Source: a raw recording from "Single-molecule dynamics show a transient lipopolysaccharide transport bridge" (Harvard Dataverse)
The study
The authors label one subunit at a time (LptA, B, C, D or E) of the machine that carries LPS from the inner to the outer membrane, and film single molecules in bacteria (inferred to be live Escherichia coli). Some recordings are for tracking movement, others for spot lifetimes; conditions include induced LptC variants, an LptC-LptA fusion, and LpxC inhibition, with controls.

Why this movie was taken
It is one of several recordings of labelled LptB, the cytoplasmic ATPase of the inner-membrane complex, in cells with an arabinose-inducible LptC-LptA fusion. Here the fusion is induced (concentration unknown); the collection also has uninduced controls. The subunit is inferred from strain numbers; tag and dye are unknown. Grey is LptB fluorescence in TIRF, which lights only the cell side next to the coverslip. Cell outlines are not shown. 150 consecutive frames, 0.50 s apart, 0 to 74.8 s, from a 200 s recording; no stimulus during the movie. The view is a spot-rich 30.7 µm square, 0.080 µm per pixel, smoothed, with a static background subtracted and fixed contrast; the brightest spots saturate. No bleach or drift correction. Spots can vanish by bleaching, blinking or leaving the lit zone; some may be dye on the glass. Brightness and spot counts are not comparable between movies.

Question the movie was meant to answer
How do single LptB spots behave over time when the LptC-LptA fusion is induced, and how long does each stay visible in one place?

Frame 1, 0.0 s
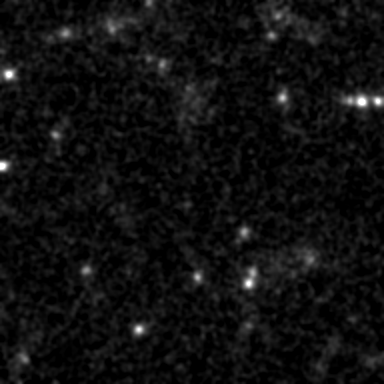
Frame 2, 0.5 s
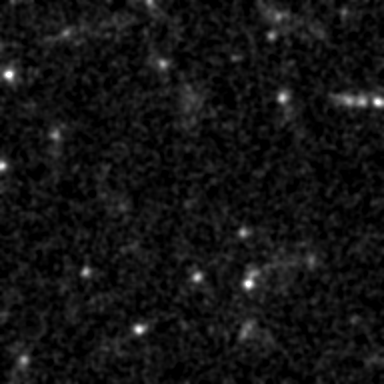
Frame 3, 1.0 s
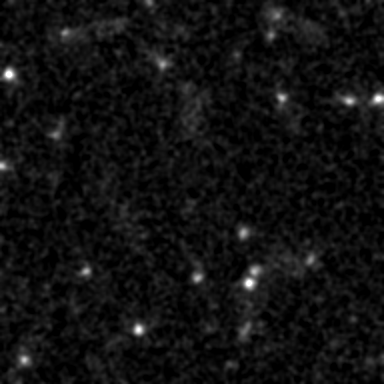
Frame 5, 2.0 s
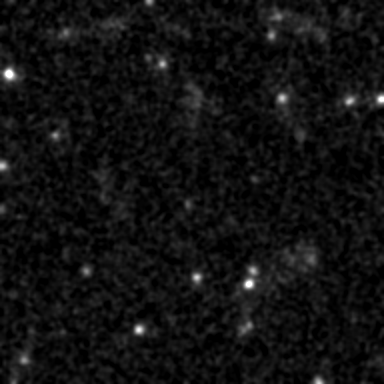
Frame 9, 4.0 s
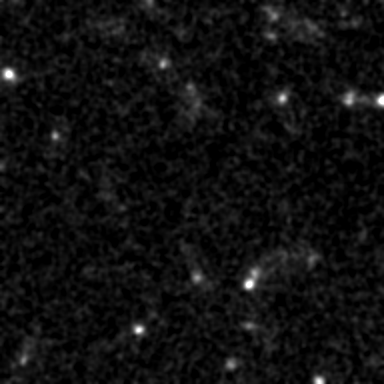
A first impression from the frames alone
Held LptB often sits at one end of its mobile streak, as if holding sites were polar or septal. Seen: where a compact LptB spot and haze occur together, the haze usually extends from one side of the spot only. Examples are the tail spot near the row (2.0 to 38 s), the upper-left cell (12.6 to 14.6 s), the always-present isolated spot (1.0, 4.0, 15.6 s), the alternating ends and the far arc end. Several paired sites are about 3.2 to 3.7 µm apart, which would suit a cell length. Established: older outer-membrane proteins in E. coli tend to accumulate toward poles, while new material enters along the body and septum. Inference: bridges may form or last best near poles or septa, perhaps because LptD-LptE is less mobile there. The notes describe tails but never draw out this one-sided pattern. A TIRF contact patch that ends before the real pole would mimic it.

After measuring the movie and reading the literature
Some held LptB spots sit at rod ends
Across six movies, 12 of 26 long-held spots of the LPS-transport protein LptB lay within half a micrometre of the end of a cell's glowing outline, where chance predicts 6 or 7, but the excess depends on how ends are drawn and fades when doubtful sites are removed, so a preference for poles is neither shown nor excluded.

The test this claim needs, cell outlines with known poles and septa, cannot be run on these files. Everything below is relative to the TIRF footprint, the rod-shaped haze left by averaging moving LptB.

LptB is the inner-membrane motor of the LPS transporter. The first reader saw compact, held spots with haze on one side only and suggested polar or septal holding. Of the six named sites, two are clearly terminal: the upper-left cell (haze 22.0 on one side, 0.2 on the other, spot off) and the upper alternating site (16.6 against 1.3). The tail spot is near an end but not at it. The lower alternating site is inside a second rod, and the arc and corner sites have haze on both sides.

Across six movies I measured where spots held at least 10 s lie in isolated rods. With rod ends read only from frames in which no nearby spot was lit, 12 of 26 were within 0.5 µm of an end, against 6.5 expected (p 0.015). Brief detections in the same rods were not enriched (25 of 101, 26.2 expected). This favours a modest excess of held LptB near ends.

Several results go the other way. Removing a rod whose ends are defined by its own spots, and one spot that may be off the cell, leaves 9 of 23 (p 0.083); restoring two interior sites gives 9 of 25 (p 0.12). One edge rule gave no excess (7 of 28, 6.2 expected), although spot glow probably pushed its ends outward. An automated one-sidedness score found none, with a bias of the same kind. The main movie alone has 3 of 6. I tried several end definitions, with p from 0.001 to 0.44, and did not correct for that.

Averaging, cropping and the background subtraction could have shaped the ends: a mean over frames mixes bright early haze with dim late haze, spot glow widens rods, and the crop cuts some cells. Dye on glass and TIRF contact edges could mimic single terminal sites.

No excess appears at mid-rod (6 of 26, 5.2 expected), so septal holding is not supported. Terminal sites occur in both induced and uninduced cells (9 of 20 and 3 of 6), so the fusion is not implicated.

The nearest opened paper (PMC11898776) reports that new LPS in E. coli does not enter at old poles while LptD is all round the cell. Polar-held LptB would sit awkwardly with that. The source paper could not be opened.

Conclusion: terminal held spots exist. A modest preference for ends is possible but not established, and its cause is untested.

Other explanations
1. True polar holding of LptB. For: 12 of 26, and no matching excess of brief detections. Against: fragile count; published LPS insertion avoids old poles. About 15-20%.

2. Septal holding. Against: central 20% of rods 6 of 26, 5.2 expected. Junctions between touching rods were not tested. Low.

3. TIRF contact edge, or a spot near a curved cap, taken for a pole. Cannot be tested without outlines. It could explain single cases.

4. Dye on glass beside cells. For: (138,330) leaves no haze when dark; 2-12 long-held spots per field lie off the automated footprint, an upper bound because some, such as (55,135), are inside rods. Likely for individual sites.

5. Polar aggregates of labelled protein. For: end spots brighter (median 89 vs 61, using uncorrected ends). Against: many disappear in one or two steps. Low to moderate.

6. Chance and analysis choice: see best explanation.

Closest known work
Nearest: PMC11898776 (opened). In E. coli, new LPS appears along the cylinder and at the division site but never at old poles; LptD is all round the periphery, and bridge formation is proposed as the controlled step. Same: where Lpt bridges act along E. coli. Differs: tracks LPS and fixed LptD, not single LptB. What would be left as new is only the position of single held LptB spots, unproven here and in tension with that paper if the ends are old poles.

PMC11912417 (opened): LptD islands randomly distributed; LPS insertion widespread except at poles; old OmpF strongly polar, old LPS mildly. No inner-membrane Lpt subunit.

PMC9938171 (opened): Brucella LptC and LptF at the new pole and division site, LptD dispersed. A polar-growing species.

PMC5852019 (opened): a colicin bridge makes inner-membrane TolA adopt outer-membrane mobility and pushes it towards poles; the LPS pathway is named as a possible parallel. Another system.

PMC12977461 (opened): polar phospholipid-transport proteins; says LPS insertion spares poles.

PMC9242858 (abstract only): old outer-membrane proteins segregate to poles.

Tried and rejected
My first submitted conclusion, 'no preference for ends, not supported', was wrong in its certainty. It rested on one edge rule and one biased score.

Every version of the axial count (long-held sites within 0.3 µm; within 0.5 µm of an end):
- Uncorrected haze, first rule, a check: 11 of 28 (4.0 expected, p 0.001); 12 (6.7, p 0.019).
- Bleach-corrected, gap-tolerant rule, a check: 6 of 28 (3.7, p 0.16); 7 (6.2, p 0.44).
- The two changes separated, a check: correction alone 7 of 27 (p 0.068) and 10 (p 0.070); rule alone 9 (p 0.007) and 10 (p 0.065). So the earlier statement that the excess vanished because of bleaching was incomplete.
- A check also dropped a rod carrying a terminal site, other5 (265,270). Restoring it: correction alone 8 of 28 (p 0.031) and 11 (p 0.037); correction with gap rule 7 of 29 (p 0.083) and 8 (p 0.31).
- Hand-drawn ends, not blind, a check: 9 of 27 (p 0.006) and 11 (p 0.025).
- Spot-off frames per site, a check: 9 of 23 (p 0.002) and 12 (p 0.002). Overstated: it omits five sites that were almost never off and counts other6 (208,90), a failed end fit, as terminal.
- Spot-off frames per rod end, a check, with failed rods removed: used as the main result.
No correction was made for the number of versions.

One-sidedness score: long-held sites slightly less one-sided than random (mean percentile 0.43 induced, 0.42 uninduced; main 0.39, KS p 0.008). Not relied on: glow outside the mask makes bright spots look symmetric, and its random points include the side edges of bundles. It still gave 0.96-0.98 for two terminal sites.

Planted mask test on one spot-free rod: only small end shifts, up to 0.2 µm; it did not include spot glow. Haze including spot-on frames was replaced by a check.

Other: mid-rod excess of brief spots (7 of 13, p 0.006) did not hold with better ends (5 of 14, 2.8 expected). Brief detections away from long-held sites avoid ends (4 of 57, 14.2 expected), but removing the area round terminal sites causes some of this. Paired sites 3.2-3.7 µm apart: the alternating pair (3.7 µm, from coordinates) spans two rods, so it is not a pole-to-pole distance.

